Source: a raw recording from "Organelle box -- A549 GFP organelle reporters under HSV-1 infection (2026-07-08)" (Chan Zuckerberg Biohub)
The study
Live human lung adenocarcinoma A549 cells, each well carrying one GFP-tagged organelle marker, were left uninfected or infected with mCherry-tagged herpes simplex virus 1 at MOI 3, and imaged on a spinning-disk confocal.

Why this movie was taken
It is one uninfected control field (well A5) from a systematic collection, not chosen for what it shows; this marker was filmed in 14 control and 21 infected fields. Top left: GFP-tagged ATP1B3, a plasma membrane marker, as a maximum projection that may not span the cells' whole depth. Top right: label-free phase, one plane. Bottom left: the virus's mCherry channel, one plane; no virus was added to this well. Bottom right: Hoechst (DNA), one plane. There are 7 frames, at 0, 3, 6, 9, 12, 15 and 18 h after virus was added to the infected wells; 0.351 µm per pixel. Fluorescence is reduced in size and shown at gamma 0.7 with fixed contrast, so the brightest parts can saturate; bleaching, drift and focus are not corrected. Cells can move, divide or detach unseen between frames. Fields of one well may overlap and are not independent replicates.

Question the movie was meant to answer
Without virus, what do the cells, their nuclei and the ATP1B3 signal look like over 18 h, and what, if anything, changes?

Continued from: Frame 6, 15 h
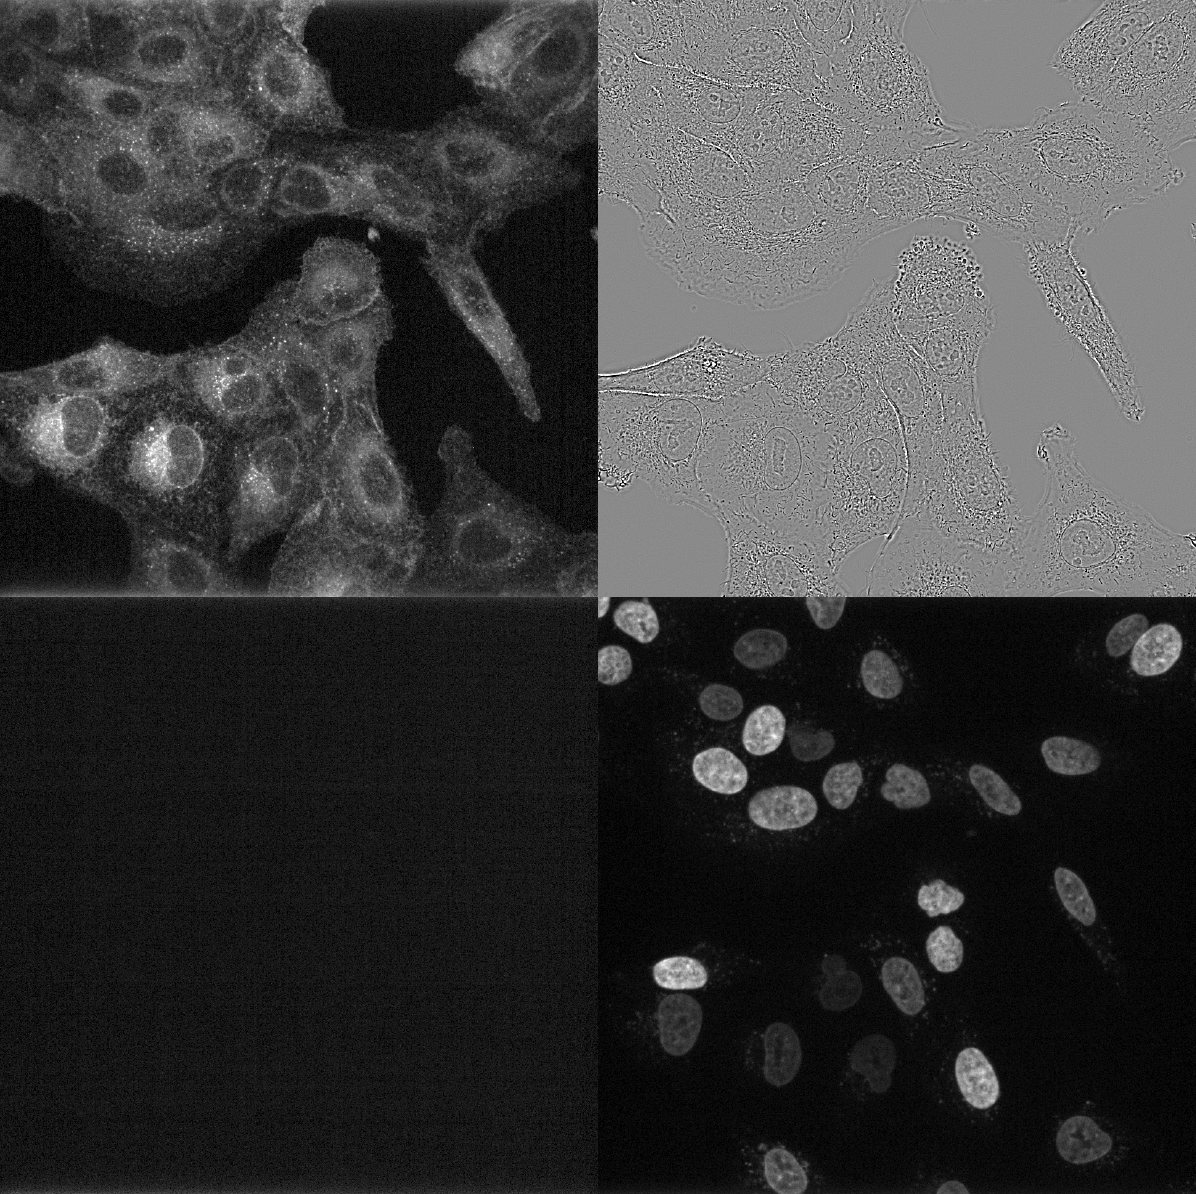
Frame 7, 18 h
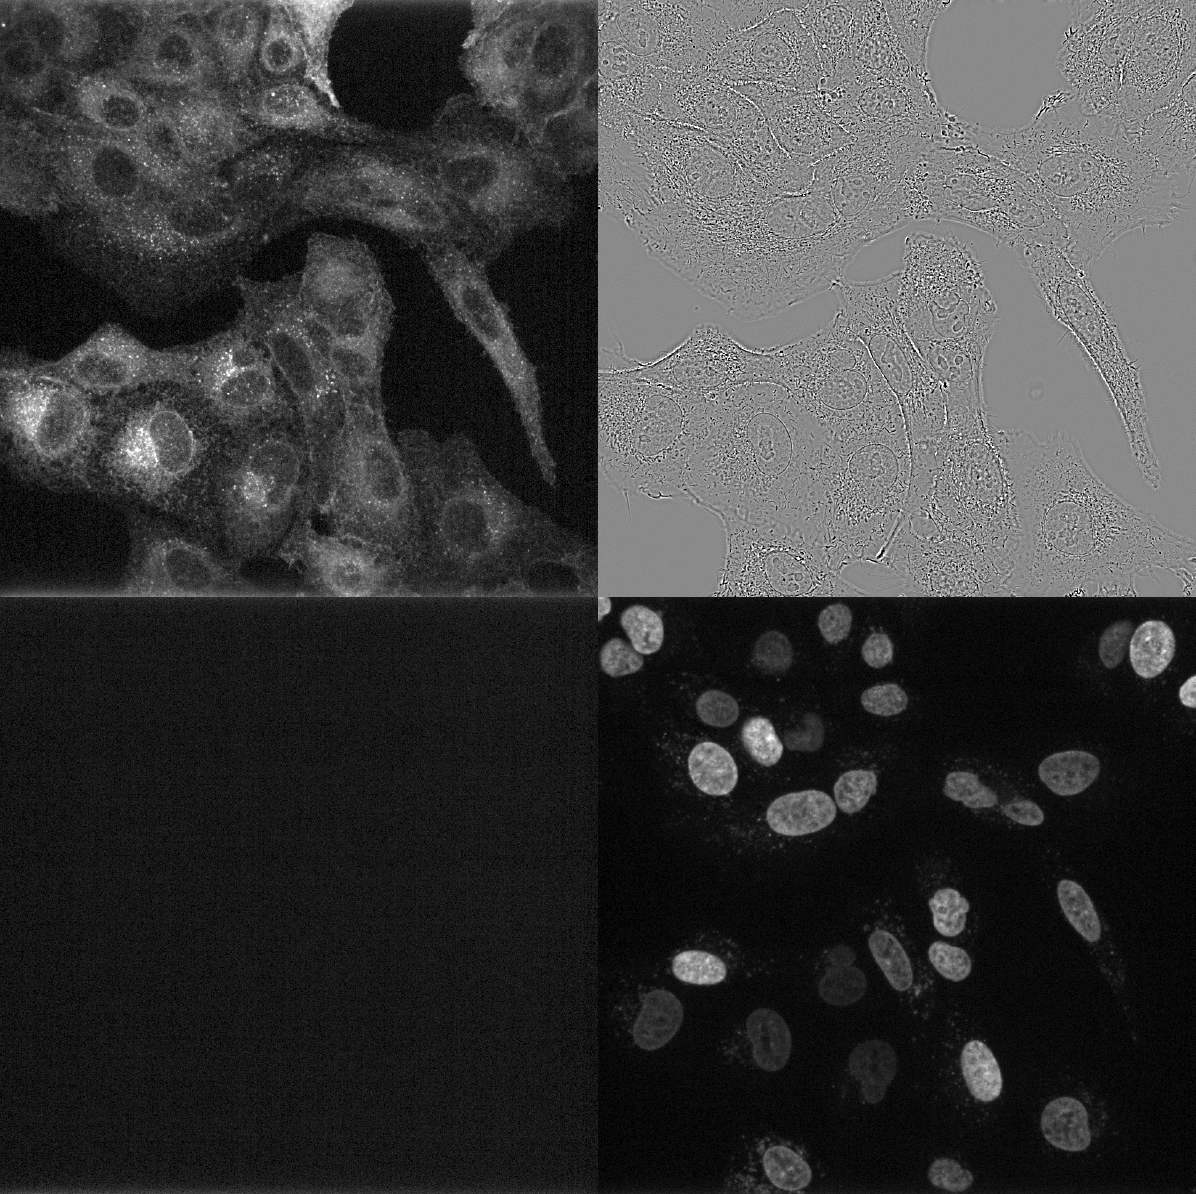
The uninfected cells are still dividing, respreading and linking up at 18 h. The blebbed upper daughter of the middle group has lost its beaded margin and flattened. Both nuclei there are smoother, one still lobed, which supports mitotic-exit blebbing in my 15 h note. At the upper-island edge, one oval nucleus has been replaced by two smaller ones, probably another division, though a cell arriving from above could account for one of them. A neighbouring cell at the field edge shows strong ATP1B3 along its narrow border.

Cells in the bridge have shifted outward and aligned along it, with nuclei probably deformed by crowding or overlap. The middle group now touches the upper island through a pointed process. The spindle cell has stretched further, and the lower-right cell has broadened its protrusion.

The juxtanuclear ATP1B3 pools and the micronucleus-like body persist, and mCherry stays empty. This control therefore changes mainly through division, motility and spreading: cells now cover about three quarters of the field, against about half at 0 h. Mean ATP1B3 per cell-covered area is down by roughly a third over the same time, but the field total is steady, so spreading thinner, with some bleaching or focus change, can explain it without net loss of the pump. There is no widespread rounding.

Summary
These uninfected A549 cells divide, flatten, migrate and remake contacts while holding the Na⁺/K⁺-ATPase β3 subunit both on internal membranes and at the surface. In other work, β subunits assemble with α in the ER, and only assembled complexes pass through the Golgi to the plasma membrane (PMC8192048). Here, ATP1B3 marks edges, protrusions and contacts, plus perinuclear membranes and puncta.

At 0 h, paired condensed chromatin masses in the upper island and at the lower edge fit late mitosis; by 3 h both pairs had respread. Further divisions, inferred from one nucleus being replaced by two, probably occurred in the lower island and the branched right-hand cell (0–3 h), upper island (9–12 h), middle group (12–15 h) and, less surely, upper-island edge (15–18 h). The middle-group daughter lost its blebs and flattened by 18 h. Cells from the right-hand group dispersed, while islands joined into a more continuous sheet, with cell cover rising from about 48% to 76% of the field. In the lower island a one-sided juxtanuclear ATP1B3 pool was present before division at 0 h, in both daughters at 3 h, and throughout later frames, apart from a more ring-like view of one daughter at 6 h.

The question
The movie answers this partly. Without virus, cells stay attached and spread, with no widespread rounding or lysis; most nuclei remain smooth interphase ovals with nucleoli, and mCherry stays empty in every frame. ATP1B3 persists at surface and internal membranes. Its mean signal per cell-covered area falls by about a third, but the field total is steady, so thinner spreading can explain it, with bleaching and incomplete projection depth as possible contributors. Two other control fields also fall, by about a quarter and a seventh; one infected field checked falls by about three quarters while its cell cover shrinks. Mean nuclear Hoechst also drops by nearly half here and by about 35–45% in those controls, so fading of the dye is not itself a virus effect; bleaching, dye loss, nuclear flattening and division could all contribute. Division is best supported at 0–3 h and 9–15 h. Three-hour gaps hide most mitoses, cells cross the field edges, and one field cannot establish rates or typical variability.

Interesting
1. Lower-island cells combine dim Hoechst nuclei with strong juxtanuclear ATP1B3 throughout, including the probable daughters, and one dim-nucleus upper-island cell shows the same at 9–12 h. They could be a related group with greater dye efflux (ABCG2 exports Hoechst in other work, PMC5381900) and a larger secretory or recycling pool. Across all nuclei here the inverse trend is weak; it is clear from 9 h in one other control field and absent in another, so it is not general and focal height may contribute. Test with z-stacks, an ABCG2 inhibitor, and Golgi, Rab11 and LAMP1 markers.

2. The micronucleus-like body persists for 18 h. It is separate only at 0 h and abuts its nucleus from 3 h; at about 7 µm, roughly half the nucleus's width, it is large for a micronucleus, so a lobe or small second nucleus is possible. A neighbouring nucleus carries a bud from 0 h. This could reflect shared chromosomal instability. Confidence is good for the shapes, low for the origin. Test with lamin, cGAS and centromere labels and lineage tracking.

3. Faint Hoechst specks surround many nuclei and become more numerous, with detected counts rising from about 80 to 210 here and similarly in two other controls, faster than cell cover. They sit in ATP1B3-rich cytoplasm, which fits dye collecting in endosomes or lysosomes, but mitochondrial DNA or mycoplasma are not excluded and focus could affect the count. Test with TFAM and LAMP1 co-labelling and mycoplasma PCR.

